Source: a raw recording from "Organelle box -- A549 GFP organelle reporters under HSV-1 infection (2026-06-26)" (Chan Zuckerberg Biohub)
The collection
Live A549 human lung adenocarcinoma cells, each well carrying one GFP-tagged organelle marker, are filmed uninfected or infected with mCherry-tagged herpes simplex virus 1 (HSV-1) at MOI 3. For this marker there are 32 infected fields (wells B3, C3) and 9 uninfected fields (well A3).

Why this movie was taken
It is one infected field from well B3, not chosen for what it shows. Top left: GFP-tagged SLC3A2, a plasma membrane marker, as a maximum projection that may not span the cells' whole depth. Top right: label-free phase reconstructed from brightfield, one plane. Bottom left: the virus's mCherry, which fills infected cells, one plane. Bottom right: Hoechst (DNA), one plane. Spinning-disk confocal, 0.352 µm per pixel. There are only 7 frames, at 0, 3, 6, 9, 12, 15 and 18 h after virus was added, so cells can move, divide or detach unseen between frames. Fluorescence is reduced in size and shown with gamma 0.7 and fixed contrast; the brightest parts can saturate. Bleaching, drift and focus are not corrected. Fields of one well may overlap and are not independent replicates.

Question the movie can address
Over 18 h after virus is added, what happens, if anything, to the SLC3A2 signal, cell shape, viral mCherry and DNA staining, and when?

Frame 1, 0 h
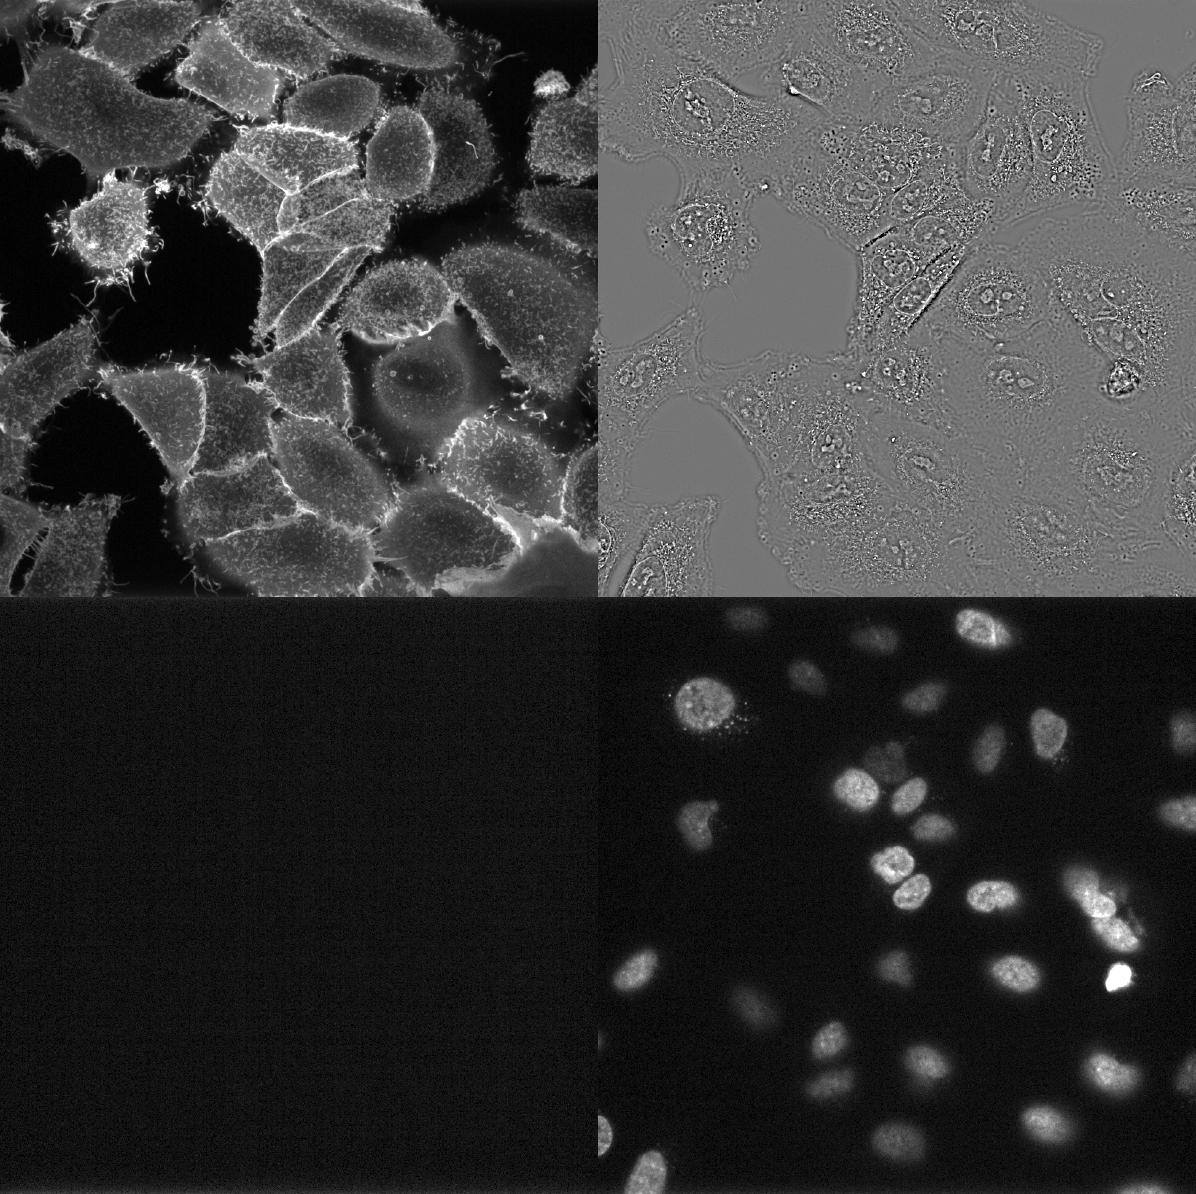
These A549 lung carcinoma cells are still in their pre-expression state: virus has just been added, and viral mCherry is at background because no cell has yet made detectable reporter. SLC3A2 (CD98 heavy chain) is a single-pass membrane glycoprotein that carries amino acid transporters such as LAT1 to the surface and binds β1 integrins. Its GFP tag therefore outlines the plasma membrane, strongest where neighbouring membranes abut, and fills fine protrusions and retraction fibres at free edges. Speckles over the cell bodies are probably microvilli and ruffles, perhaps with some endosomes. Expression or the captured depth differs between cells, since some look smooth and dim.

Most cells are well spread in flat islands with open gaps; phase shows granular cytoplasm around nuclei with distinct nucleoli, and Hoechst shows mostly smooth oval nuclei. One more compact cell bristles with protrusions, and one small, intensely stained nucleus coincides with a shrunken granular body, probably a cell already dying, too early to blame on infection.

In other work, HSV-1 delivers its genome to the nucleus, expresses genes in a cascade, shuts down host protein synthesis, remodels chromatin and rounds cells up. The experiment asks whether and when the surface marker, adhesion and nuclei change relative to mCherry onset.

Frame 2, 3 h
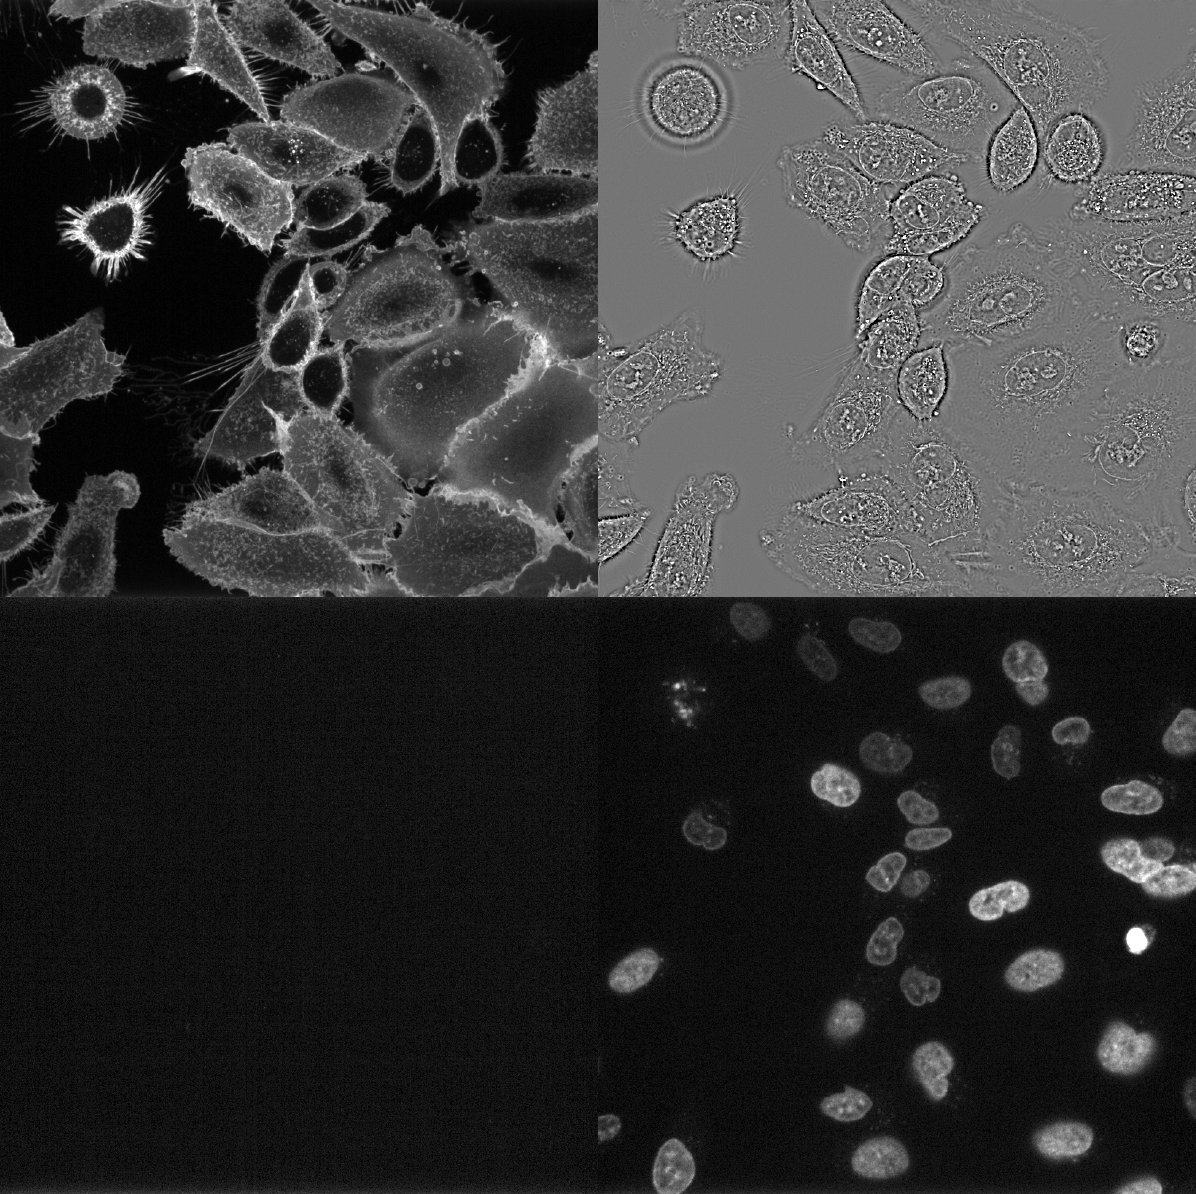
Before any detectable reporter expression, part of the island is losing its spread shape: viral mCherry remains at background, yet several cells have contracted and the gap beside them has widened. SLC3A2-coated fibres trail from the shrunken cells across the vacated substrate, marking retraction from old attachments, probably through actomyosin tension and adhesion turnover. Their hollow SLC3A2 outlines fit taller cells whose tops lie outside the captured depth, rather than lost surface marker. Neighbours stay broadly spread, so the response is uneven. Two other infected fields contract over the same hours and three uninfected ones do not, so ordinary motility is unlikely; entry, early infection or something else in the inoculum could drive it.

The bristly cell has tightened further, while the large cell near it has probably become the round cell with radial fibres. That cell shows only clustered Hoechst spots; mitotic rounding, nuclear breakdown or a nucleus out of plane could each explain this. Several contracted cells have indented, rim-stained nuclei, suggesting mechanical deformation or early chromatin change, though focus contributes. One cell gathers SLC3A2 in vesicles near its nucleus, probably endosomes.

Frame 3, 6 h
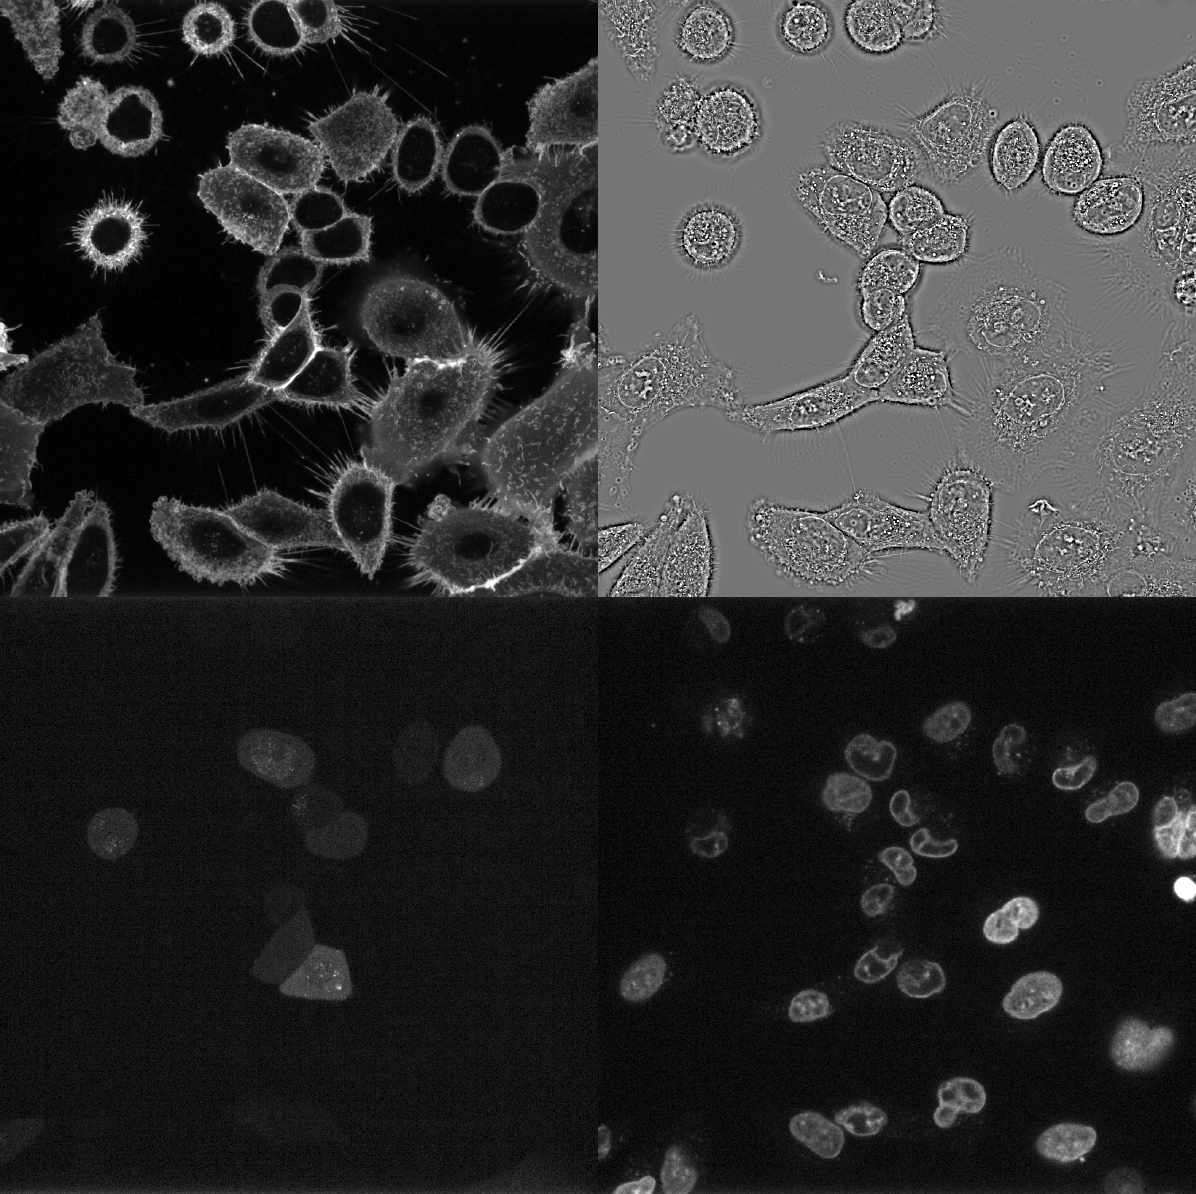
The infection has now reached detectable viral gene expression: faint mCherry fills about a dozen cells, at unequal levels, so they are probably not progressing in step. Several of the cells that had contracted by 3 h, including the bristly one, are now positive, strengthening the case that their contraction was an early infection effect. The link is loose, though: one positive cell is still fairly spread, while several round cells have little or no signal. One of these, at the field's edge, has clumped, condensed chromatin and is probably dividing.

Many reporter-positive cells have crescent-shaped or rim-stained nuclei with dim interiors. In other work, HSV-1 replication compartments displace host chromatin to the nuclear edge as they expand (PMC6832731), a probable cause here. The large negative cells mostly keep filled nuclei.

Retraction has spread even to these negative cells, opening gaps crossed by SLC3A2-coated fibres: SLC3A2-bearing membrane covers about half the field, down from about four fifths at 0 h. The marker remains strong at surviving contacts, so cells lose spreading while it is still in place. Left of the central chain, a spread and an elongated cell, apart at 3 h, now touch end to end.

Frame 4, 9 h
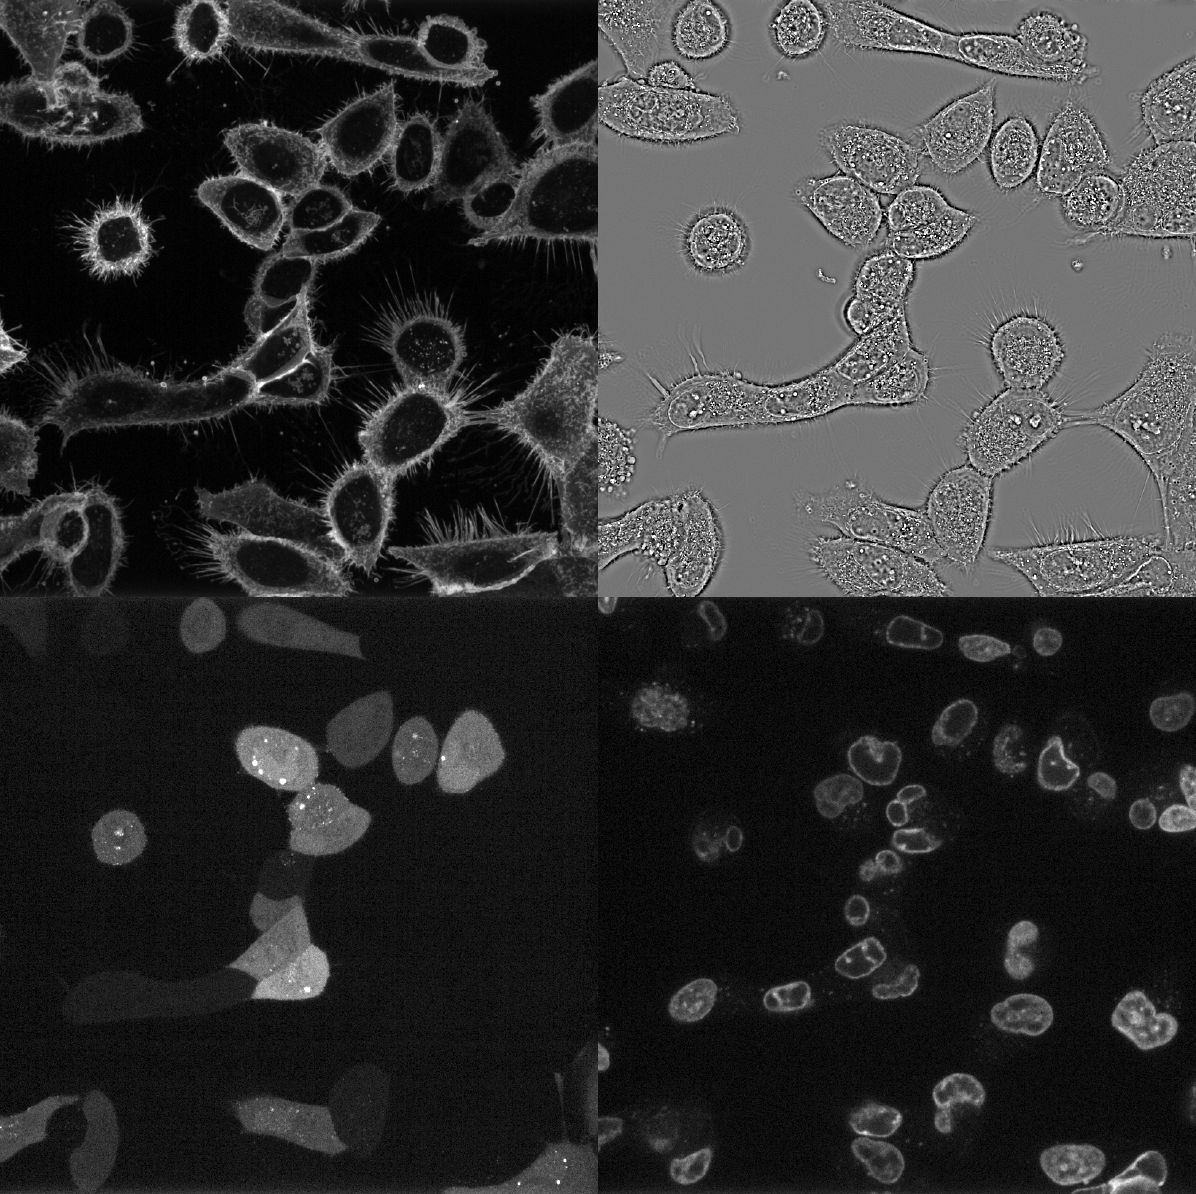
Viral expression has accelerated and spread: cells already positive at 6 h now hold much more mCherry, and nearly twice as many are detectable. Bright mCherry puncta have grown in several strong expressers; they could be lysosomal reporter, aggregates or viral assembly sites.

Two cells have probably fused. The spread and elongated cells that touched at 6 h now form one long body around two separated nuclei, with no SLC3A2 or phase border and the same weak mCherry at both ends. One nucleus is hollow and rim-stained, the other still filled, as if cells at different stages now share cytoplasm. In other work fusion is rare in ordinary HSV-1 infection (PMC5962101), so a hidden border cannot be excluded.

Retraction has overtaken most large spread cells. Two central ones are compact with dense SLC3A2-coated fibres, yet lack detectable mCherry. Contraction is reversible, however: the round cell with scattered Hoechst spots has apparently re-spread, with its nucleus back in view and mCherry barely above background, so its nucleus had probably been out of plane.

SLC3A2 patches now appear inside several outlines. These are probably endocytic or secretory membranes, or surface folds. More nuclei are ring-stained, extending chromatin margination.

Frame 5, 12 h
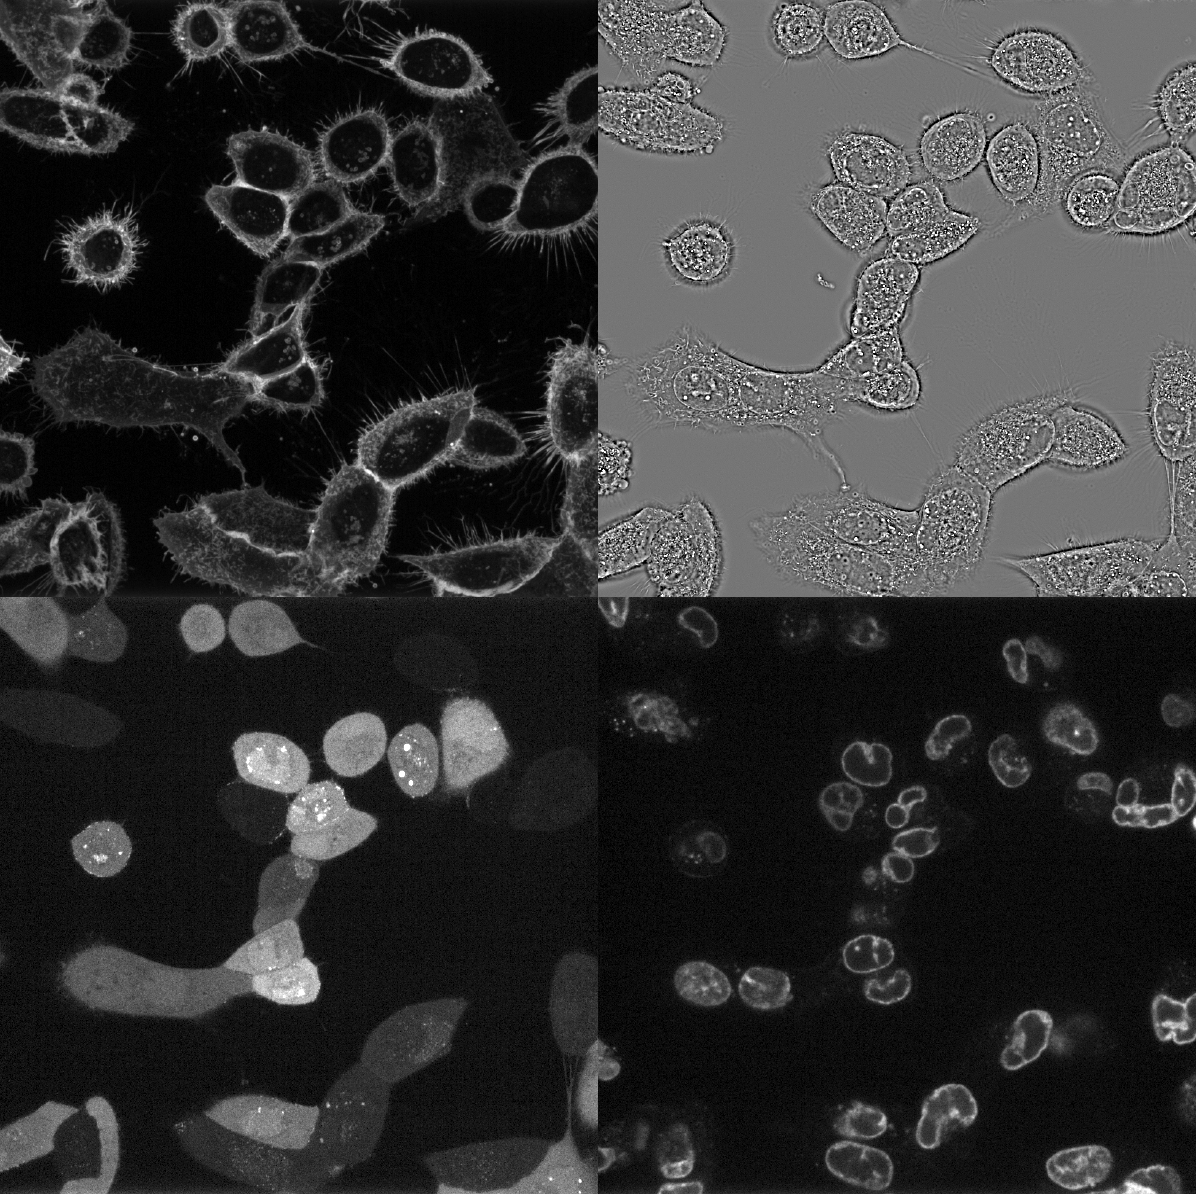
Viral expression now reaches all but a few cells: early expressers brighten, and most cells negative or barely positive at 9 h carry mCherry. Of the two compact central cells, one is now positive and its nucleus has become rim-stained, while its smaller partner is still at background. Contraction preceded detectable reporter in both, which favours an early infection effect, though shared signals remain possible.

Contraction is not a one-way path. The long two-nucleus body has brightened about fivefold, flattened and extended a new process, its nuclei now side by side, which supports a shared cytoplasm. A bright cell near the top of the cluster has spread into a thin, dim SLC3A2 sheet. Infected cells therefore keep working adhesion and actin machinery. Others still retract, including an upper elongated cell now rounded with a trailing tail.

In the lower group, a cell with little or no mCherry at 9 h and its weakly positive neighbour now show similar mCherry and no clear border, a second possible fusion. Two cells above the cluster likewise appear as one oval body.

SLC3A2 persists at surfaces and contacts, with internal patches in some cells. Bright mCherry puncta have enlarged or clustered. Dots bordering one dim cell could be virus acquired from neighbours, but this is unproven.

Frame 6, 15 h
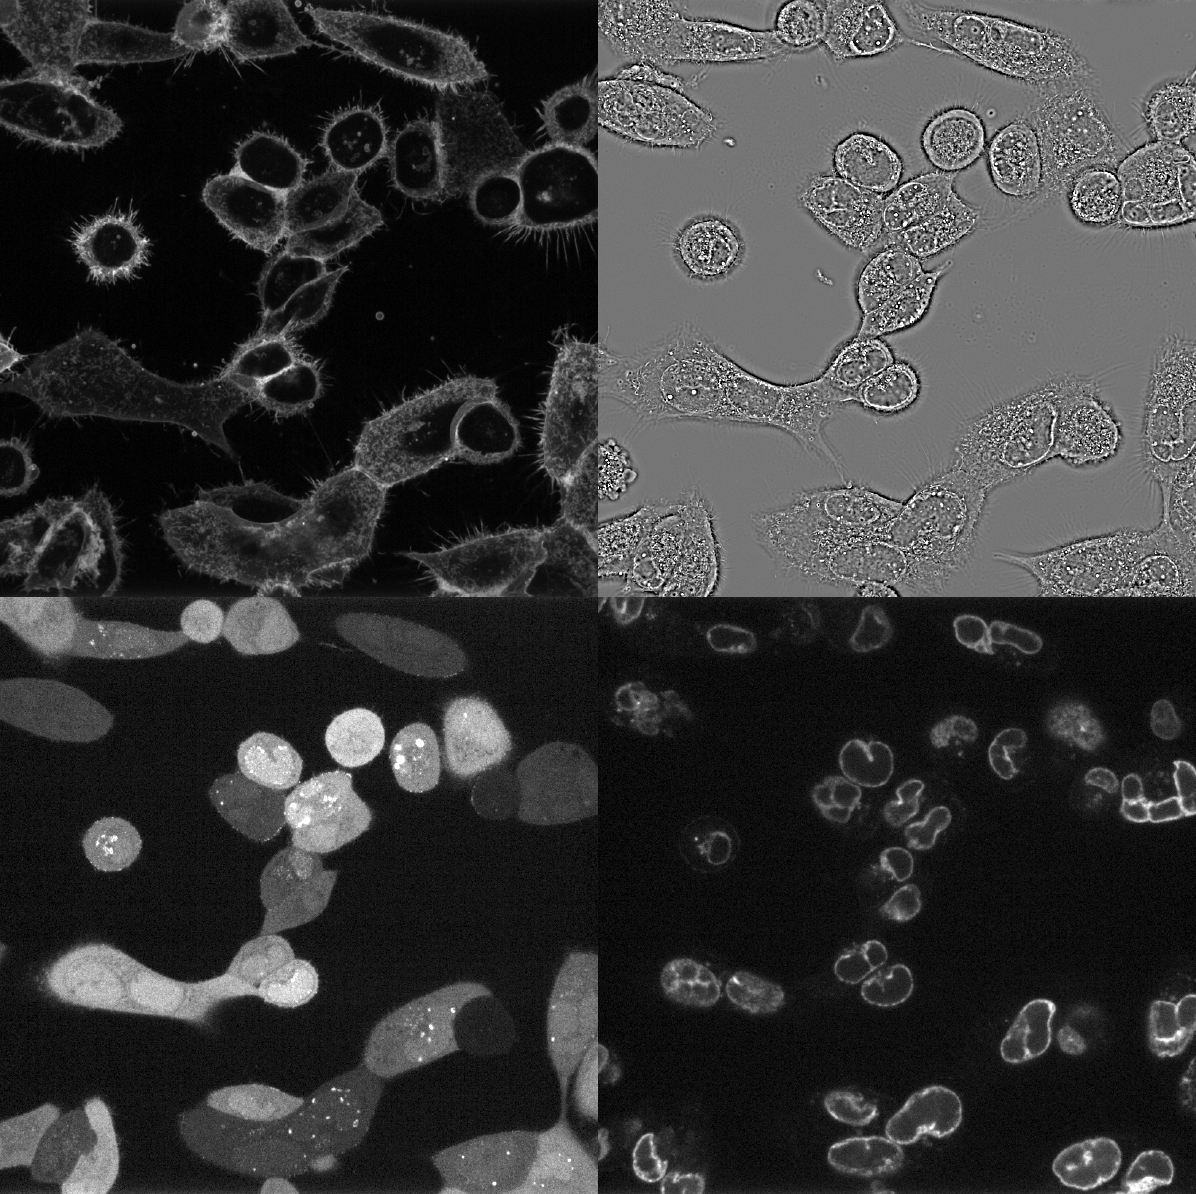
Viral expression keeps rising in the late starters, and the long two-nucleus body has brightened sharply. Its mCherry is now brighter over both nuclei, a pattern shared by many other positive cells, so the reporter probably enters the nucleus. Coarse mCherry puncta now fill moderate and weak expressers in the lower group, so they are not confined to strong expressers.

Cell shape still diverges. The rounded body above the cluster has flattened into a spindle with two nuclei while gaining mCherry, whereas the chain's end pair and upper cluster cells have rounded further. A nearly negative lower cell has rounded against its positive neighbour, so shape still does not track reporter level.

In the lower group, the two weakly positive cells, separate at 9 h, now match in mCherry around two nuclei with no SLC3A2 border between them, strengthening fusion; the bright SLC3A2 contact with their stronger neighbour has thinned. SLC3A2 still marks surfaces and contacts, but it is dimmer: signal per covered area is about 40% below 0 h, while uninfected fields keep theirs. Reduced synthesis, turnover or cell height could contribute. Hollow, rim-stained nuclei now predominate, consistent with advancing viral replication compartments.

